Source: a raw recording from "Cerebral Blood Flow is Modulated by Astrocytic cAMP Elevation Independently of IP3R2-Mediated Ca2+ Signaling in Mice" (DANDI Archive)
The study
Astrocytes wrap the brain's blood vessels. The authors ask whether raising astrocyte cAMP changes vessel diameter, and whether this needs calcium release through the IP3 receptor type 2 (IP3R2). bPAC, a bacterial enzyme that makes cAMP under blue light, is expressed in mouse cortical astrocytes by AAV. Control mice and IP3R2 knockouts are comparisons.

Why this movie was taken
It is one of many recordings of vessels or astrocyte signals around a light pulse. Male bPAC mouse, 11 weeks, ketamine-xylazine anaesthesia; the file lists an Itpr2 mutant strain, but the caption does not call the animal a knockout, so its IP3R2 genotype is unsure. One-photon macroscope view of somatosensory cortex from above; albumin-mScarlet labels plasma, so vessels are bright. Left: fluorescence. Right: smoothed change from the first 18 s, -5% black to +5% white; bright lines on both walls mean widening, dark lines narrowing, one of each movement. Clip 0 to 119.2 s, 0.8 s per frame (4 raw frames averaged). Blue light 18.9 to 21.9 s; its leak can dim all vessels. Sideways shifts corrected and broad brightness changes divided out; slow, even brightening may be background bleaching. Scale not recorded.

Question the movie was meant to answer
Does the diameter of surface vessels change after the blue-light pulse, and if so in which vessels, in which direction and when?

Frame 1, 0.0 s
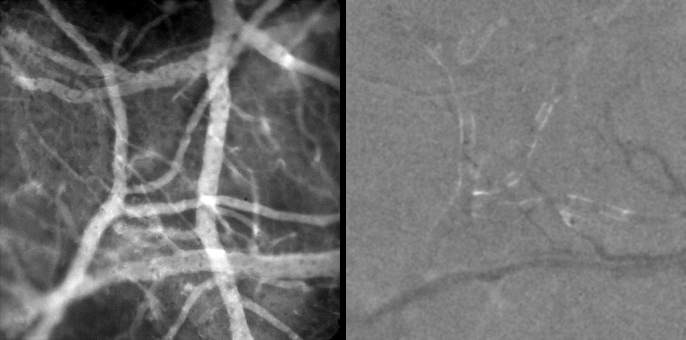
The mouse cortex is supplied by pial arterioles, whose ring-like smooth muscle sets their diameter, and drained by thin-walled veins that mostly follow passively. Arterioles dive into the tissue, where astrocyte endfeet ensheathe them and the capillaries beyond. Astrocytes can release signals that relax or contract vessel muscle; some of this signalling depends on calcium release through IP3R2. The experiment will use blue light to make bPAC raise cAMP in astrocytes and ask whether vessel calibre follows. Albumin-mScarlet fills the plasma, so it reports the lumen rather than the astrocytes or muscle.

The light is still 19 s away, so this is spontaneous activity under anaesthesia. Several slender vessels, including the left vertical trunk, the oblique branch and parts of the transverse branch, carry bright lines on both walls, so they are slightly wider than their own 18 s average. Their selective wall movement suggests they are arterioles in ongoing vasomotion. The broad lower vessel, probably a vein, instead darkens along its lumen without clear paired wall lines, which fits a fluctuation in plasma content or blood flow better than narrowing. The wide central trunk is nearly unchanged. Any light-evoked response must therefore exceed this resting fluctuation.

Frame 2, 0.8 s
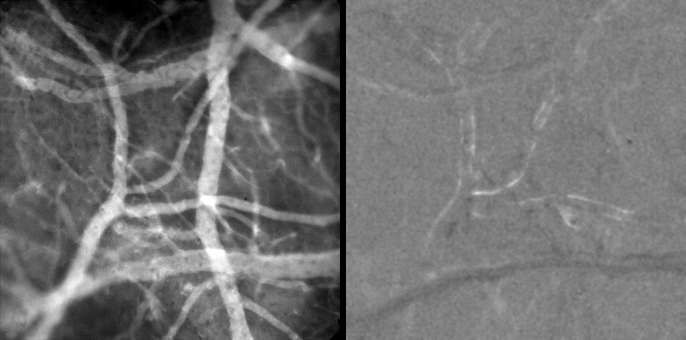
The same slender vessels stay slightly wider than their baseline average, with no light yet. Wall lines persist along the left trunk, the oblique branch and the transverse branch, which supports slow vasomotion: smooth muscle tone usually drifts over many seconds, so 0.8 s should change little. The lower curve of the oblique branch and the upper wall of the transverse branch now carry more continuous lines, but mostly on one wall. That could be uneven widening or a slight local shift, so I would not call it further dilation.

The thin winding vessel beside the central trunk, which leaves the field before its destination can be seen, was darker than average along its lumen and has now returned to near baseline, without paired wall lines. So quick a change probably reflects passing differences in red-cell packing, which displaces labelled plasma, rather than a calibre change. The broad vein itself remains slightly dim.

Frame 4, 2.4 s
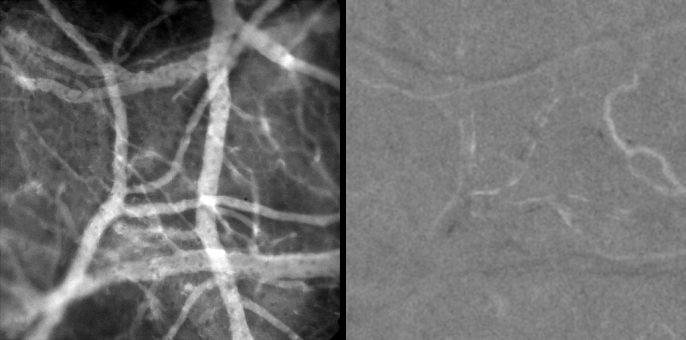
The slender arterioles are easing back toward their average calibre, still with no light. Wall lines have faded along the oblique branch and the distal transverse branch, while the left trunk keeps weaker ones. Smooth muscle tone is probably rising slightly as a vasomotion cycle turns, so a small narrowing can arise without astrocyte stimulation.

The thin winding vessel on the right behaves differently. Its plasma signal rises across the whole lumen, first in the upper segment, then through the small loop and on to the field's edge within about 1.6 s. This progression suggests plasma-rich, red-cell-poor blood passing downstream, rather than dilation, which should mark both walls.

The broad lower vein now carries a brighter lane beside a dimmer one, and the upper transverse vessel shows similar lanes. Such lanes fit blood from different tributaries running side by side with little mixing, which supports reading both as veins. Lumen brightness alone therefore cannot report diameter here.

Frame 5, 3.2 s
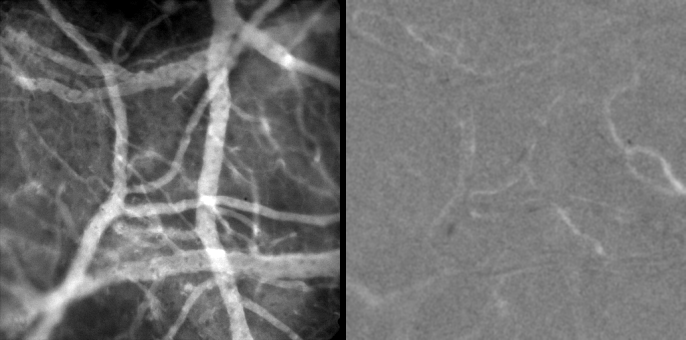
Plasma-rich blood keeps moving through the small vessels, with no light yet and no sign of a coordinated diameter change. In the thin winding vessel the excess albumin-mScarlet fades upstream and strengthens beyond the small loop, at the outlet. That downstream shift supports a passing stretch with few red cells.

A second small vessel, running obliquely from near the central trunk toward the broad lower vein, now does something similar. Its signal was confined to the upper end and now extends as one centred line to a bright spot close to the vein. Blood is therefore probably flowing that way, although a venule joining the vein and an arteriole diving into the cortex look alike here.

The bright and dim lanes in both broad veins have largely evened out, as expected if tributary inputs keep varying. The slender arterioles' wall lines weaken further, so their mild vasomotor widening is still subsiding.

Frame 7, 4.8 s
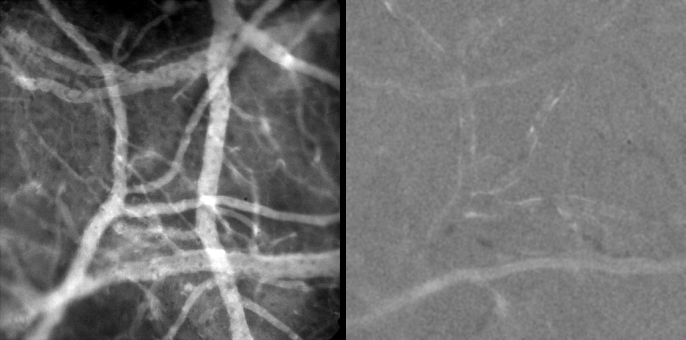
The broad lower vein now carries more plasma signal than its average, with no light yet. The rise appears at 4.0 s and by 4.8 s fills most of the lumen along its visible length, without separate paired wall lines. This fits a lower red-cell fraction or altered flow better than widening. The upper transverse vein brightens faintly too, so the cause may be shared.

The plasma-rich stretch in the thin winding vessel has left: the signal lingers at the outlet at 4.0 s and is back near baseline by 4.8 s, as expected for passing blood. In the small oblique vessel the bright line is gone, replaced by a dim patch near the vein and renewed brightness upstream, probably alternating red-cell-rich and plasma-rich stretches.

The arterioles' decline has paused rather than continued. Wall lines return on the upper oblique branch and along both sides of the left trunk, so small, uneven vasomotor swings occur over a few seconds.

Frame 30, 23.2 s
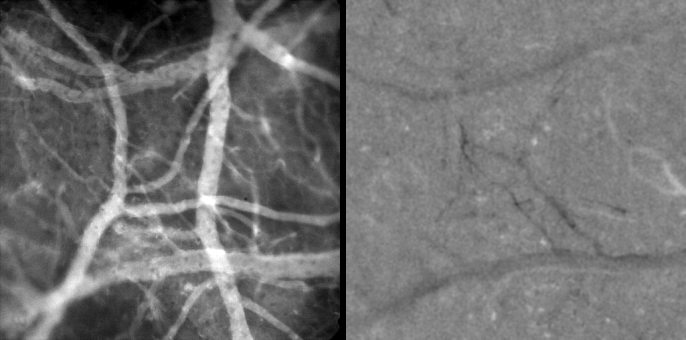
By 1.3 s after the light ends, the surface arterioles show no clear change in diameter. Before it, their vasomotor cycle had turned: the left trunk, oblique and transverse branches, 1–3% wide near 5 s, narrowed together to 1–2% below baseline at about 10–15 s and were back near it by 18 s. That is the resting swing a light response must exceed. During the pulse, both trunks and their branches dim across the whole lumen by 19.2 s and recover by 22.4 s, which fits light leakage rather than constriction. The distal transverse branch has one bright and one dark line, so it has shifted slightly. bPAC has probably raised cAMP already, but downstream signalling and muscle relaxation or contraction can take longer.

What outlasts the pulse is darkening of fine vessels between the left trunk and the broad lower vein, including the small oblique one. It emerges around 20.8 to 21.6 s and is still strong at 23.2 s. Their continuous course to the vein favours venules, probably carrying red-cell-rich blood; narrowing cannot be excluded at this width.

The winding vessel passes another plasma-rich stretch toward its outlet, and the broad vein again changes lanes, as before the light.

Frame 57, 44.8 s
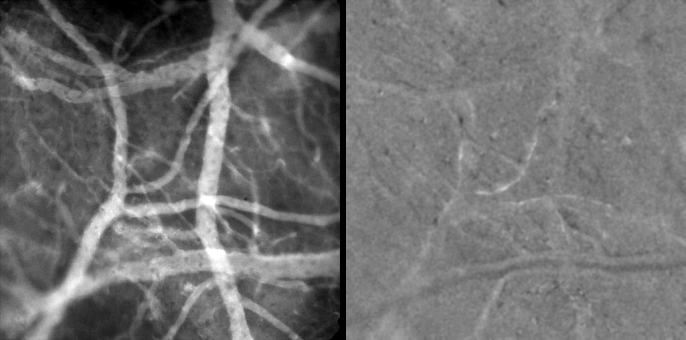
The surface arterioles widen together after the light. Bright wall lines appear in segments at about 28–30 s, 6–8 s after it ends, spread along the left trunk, oblique and transverse branches, and peak near 34–38 s: about 3–4% in the trunk and transverse branch, 7% in the lower oblique branch. They fade to 44.8 s but stay 1–2% above baseline. The lower oblique branch widens almost entirely at one wall while the other holds still, so this is uneven widening rather than displacement. The middle left trunk pairs bright with dark by 44 s, so part of it has shifted.

Smooth muscle has probably relaxed across the network and is regaining tone. The delay fits astrocyte cAMP acting through slower downstream signals. Most segments exceed their widest state before the light, by up to about threefold, so ordinary vasomotion is a weaker explanation, though not excluded. The central trunk changes by well under 1%.

The broad vein goes from dim to bright to dim again between about 40 and 44 s without lasting wall movement, as expected for changing plasma content. The fine vessels stay dark until about 29–30 s and recover by 33 s, which argues against sustained constriction.

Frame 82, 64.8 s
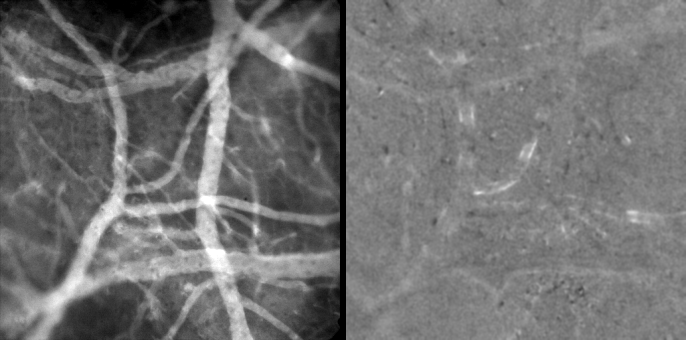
The slender arterioles dilate a second time and begin a third. They hold 1–2% above baseline from 44.8 to about 50 s, then widen together to a peak at 53–55 s: about 4% in the left trunk and 6% in the lower oblique and distal transverse branches, with bright lines on both walls of many segments. So the network had not closed back to its resting calibre since the first dilation. They then narrow quickly, reaching or passing slightly below baseline at 60–62 s, before widening again from about 63 s; by 64.8 s short segments of the oblique, distal transverse and left trunk carry bright lines on both walls. Smooth muscle is probably relaxing nearly together across branches, with local differences.

Two peaks about 18 s apart on a raised level suggest vasomotion riding on a longer relaxation. Lingering astrocyte cAMP could sustain that relaxation, but lumen diameter cannot identify the cause.

The central trunk and lower vein show no comparable paired wall movement. The winding vessel passes separate plasma-rich stretches around 60 and 63–64 s, so its brightness still tracks blood content.

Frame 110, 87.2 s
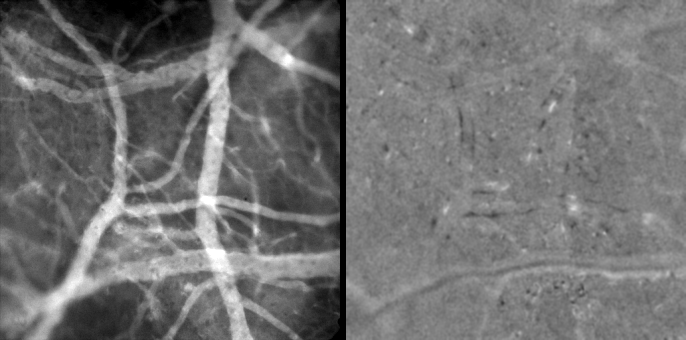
The third dilation is brief and the arteriolar network then drops below its starting calibre, about 60–65 s after the light. Widening peaks at about 65–68 s, roughly 6% in the lower oblique branch but only 1–3% elsewhere, and is over by about 71 s in the left trunk. The trunk then dips below baseline near 73–78 s, returns to it by about 80 s, and narrows again to about 2% below by 83–87 s, with dark lines on both walls of its middle part. Smooth muscle tone has therefore probably risen, with no clear easing yet at 87.2 s.

The response is uneven. The transverse branch has darkened mainly along single walls, and the lower oblique branch pairs bright with dark, so slight displacement contributes there. Just beyond the central trunk, the transverse branch gains a short bright pair at 85.6 s that persists, perhaps local relaxation. The shrinking third peak suggests that the longer relaxation has ended while irregular vasomotion continues.

The broad vein changes from a dark central lane to nearly uniform brightness and back to lanes within about 4 s, while a plasma-rich stretch crosses the winding vessel. Both still fit changing blood content rather than calibre.

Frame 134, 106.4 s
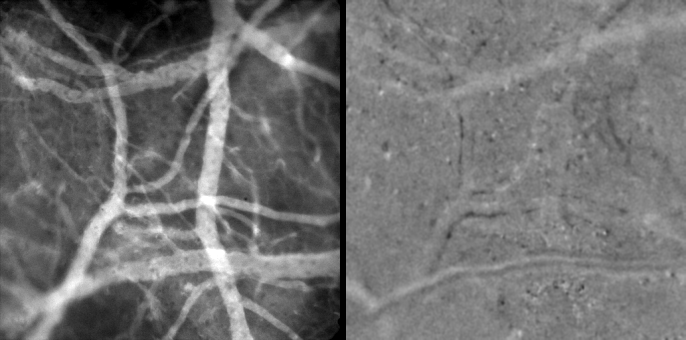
About 80–85 s after the light, the left trunk and parts of the transverse branch are slightly narrower than baseline. The trunk returns close to baseline at about 89 s, then narrows from about 91 s and stays roughly 2–3% below it from 98 to 106.4 s without clear recovery. It has a weaker dark line, not a bright one, opposite the main line. That favours uneven narrowing over displacement. The distal transverse branch darkens mainly along one wall, and the local bright pair beside the central trunk has largely faded. The lower oblique branch goes from dark to faintly bright after about 103 s, so smooth muscle tone is probably falling there first.

This slow narrowing does not look like another short vasomotor cycle. A late rise in tone after the dilations is possible, but irregular vasomotion or slow optical drift could explain part of so small a change.

The winding vessel passes dark, bright, then dark stretches within 4 s, the bright one travelling to the outlet. Meanwhile both broad veins brighten across the lumen, then the lower one returns to lanes, as expected for shifting red-cell content.

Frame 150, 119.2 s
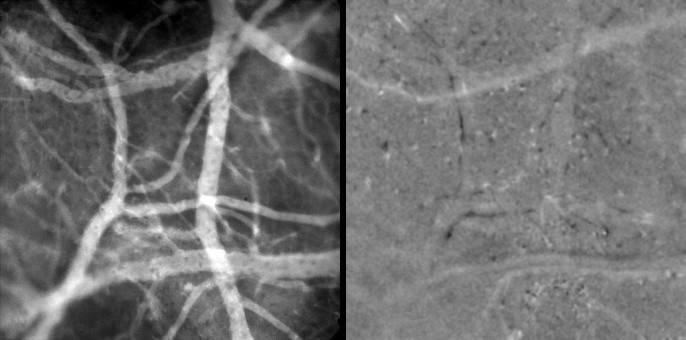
The arterioles end the clip, about 97 s after the light, with patchy, mostly one-sided residual narrowing rather than a shared change in calibre. The left trunk and proximal transverse branch stay 1–2% narrow, with dark lines mainly along one wall, so raised smooth muscle tone and slight displacement remain hard to separate. The lower oblique and distal transverse branches are back near baseline. Beyond the central trunk, the transverse branch is bright at 114.4 s but near baseline by 116 s. A short segment farther along keeps a fading bright pair, perhaps local relaxation.

The lower vein gives its clearest evidence of draining: a dark stream starts where a small tributary joins, lengthens along the adjacent wall by 116–117 s, then fades. It probably carries red-cell-rich blood, and its extension suggests flow away from the left trunk. The winding vessel similarly passes plasma-rich, then red-cell-rich blood.

Overall, only the slender arterioles show convincing calibre swings. Vasomotion was present before the light, but most segments widened more, and all for longer, from about 30 to 59 s. A delayed dilation after the light is therefore likely, with vasomotion superimposed; this movie alone cannot show that cAMP caused it.

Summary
Pial arterioles set their lumen through smooth muscle tone, and veins drain the blood they deliver. bPAC should raise astrocyte cAMP, which may alter that tone through slower signals; albumin-mScarlet shows only the plasma.

Before the light, the left trunk, oblique branch and transverse branch swung from 1–3% wide at 0–6 s to 1–2% narrow at about 10–15 s, consistent with vasomotion. During the pulse all vessels dimmed, probably from light leakage, and at 23.2 s arteriole diameter was still unchanged. From about 28–30 s the arterioles widened together, peaking at 34–38 s (about 3–4%, 7% in the lower oblique branch) and again at 53–55 s (about 4–6% in the middle trunk, lower oblique and distal transverse branches), without returning to baseline between. They fell to or below baseline at 60–62 s, had a weaker third peak at 65–68 s, and then narrowed: the left trunk lay 2–3% below baseline at 98–106 s, with patchy narrowing remaining at 119.2 s.

The broad veins repeatedly gained and lost plasma-rich and red-cell-rich lanes without lasting paired wall movement. The winding vessel carried alternating plasma-rich and red-cell-rich stretches throughout.

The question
The slender arterioles change diameter after the pulse; the central trunk (under 1%) and broad veins do not convincingly. The direction is widening, starting 6–8 s after the light ends, lasting about 30 s with two peaks, then a slight, less certain narrowing. Most segments exceed their widest state before the light. Two other recordings from the same animal, with 3 s and 1 s pulses, also show widening of about 3–4% within roughly 15 s of the light and narrowing late. One vessel in another bPAC mouse widened by about 7%, while the one control recording opened, which is blurrier, showed no comparable coordinated widening. A light-evoked dilation is therefore likely, and astrocyte cAMP its probable cause: in a cAMP-sensor recording from another bPAC mouse, the signal rose with the pulse and declined over the following minute and a half. Light alone can dilate arterioles under ketamine-xylazine (PMC5290324); one control argues against that but cannot settle it. The late narrowing is close to the limit set by small local shifts and optical drift. With uncertain IP3R2 genotype, the calcium question is untouched.

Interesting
1. The dilation has two or three peaks, at about 36, 54 and 66 s, rather than one smooth rise and fall. Vasomotion riding on a slower relaxation could explain this. Confidence is high for the peaks, low for the cause. Repeated pulses at different phases of vasomotion, with smooth muscle calcium imaging, would test it.

2. Fine vessels draining toward the lower vein darken from about 20.8 s to 30 s, outlasting the pulse, and recover by 33 s. Similar darkening recurs at about 67–72, 80–82 and 95–102 s, so passing red-cell-rich blood is more likely than a light response. Confidence is low. Two-photon line scans, with light in bPAC-negative mice, would separate these.

3. The oblique and transverse branches leave the left trunk and appear to pass across the central trunk, which barely moves, and they widen almost together with the left trunk. Yet single segments differ, and the lower oblique branch moves at one wall only. Signals conducted along the vessel wall plus local tone could explain this. Confidence is moderate for the pattern, low for the cause. Diameter correlations with gap-junction block would test it.

4. Plasma-rich pulses in the winding vessel come more often late in the clip, roughly every 6 s after about 72 s against 8–9 s before, but their spacing is not clearly more regular. Uneven cell sharing at upstream branches is one explanation; a link to light is doubtful.

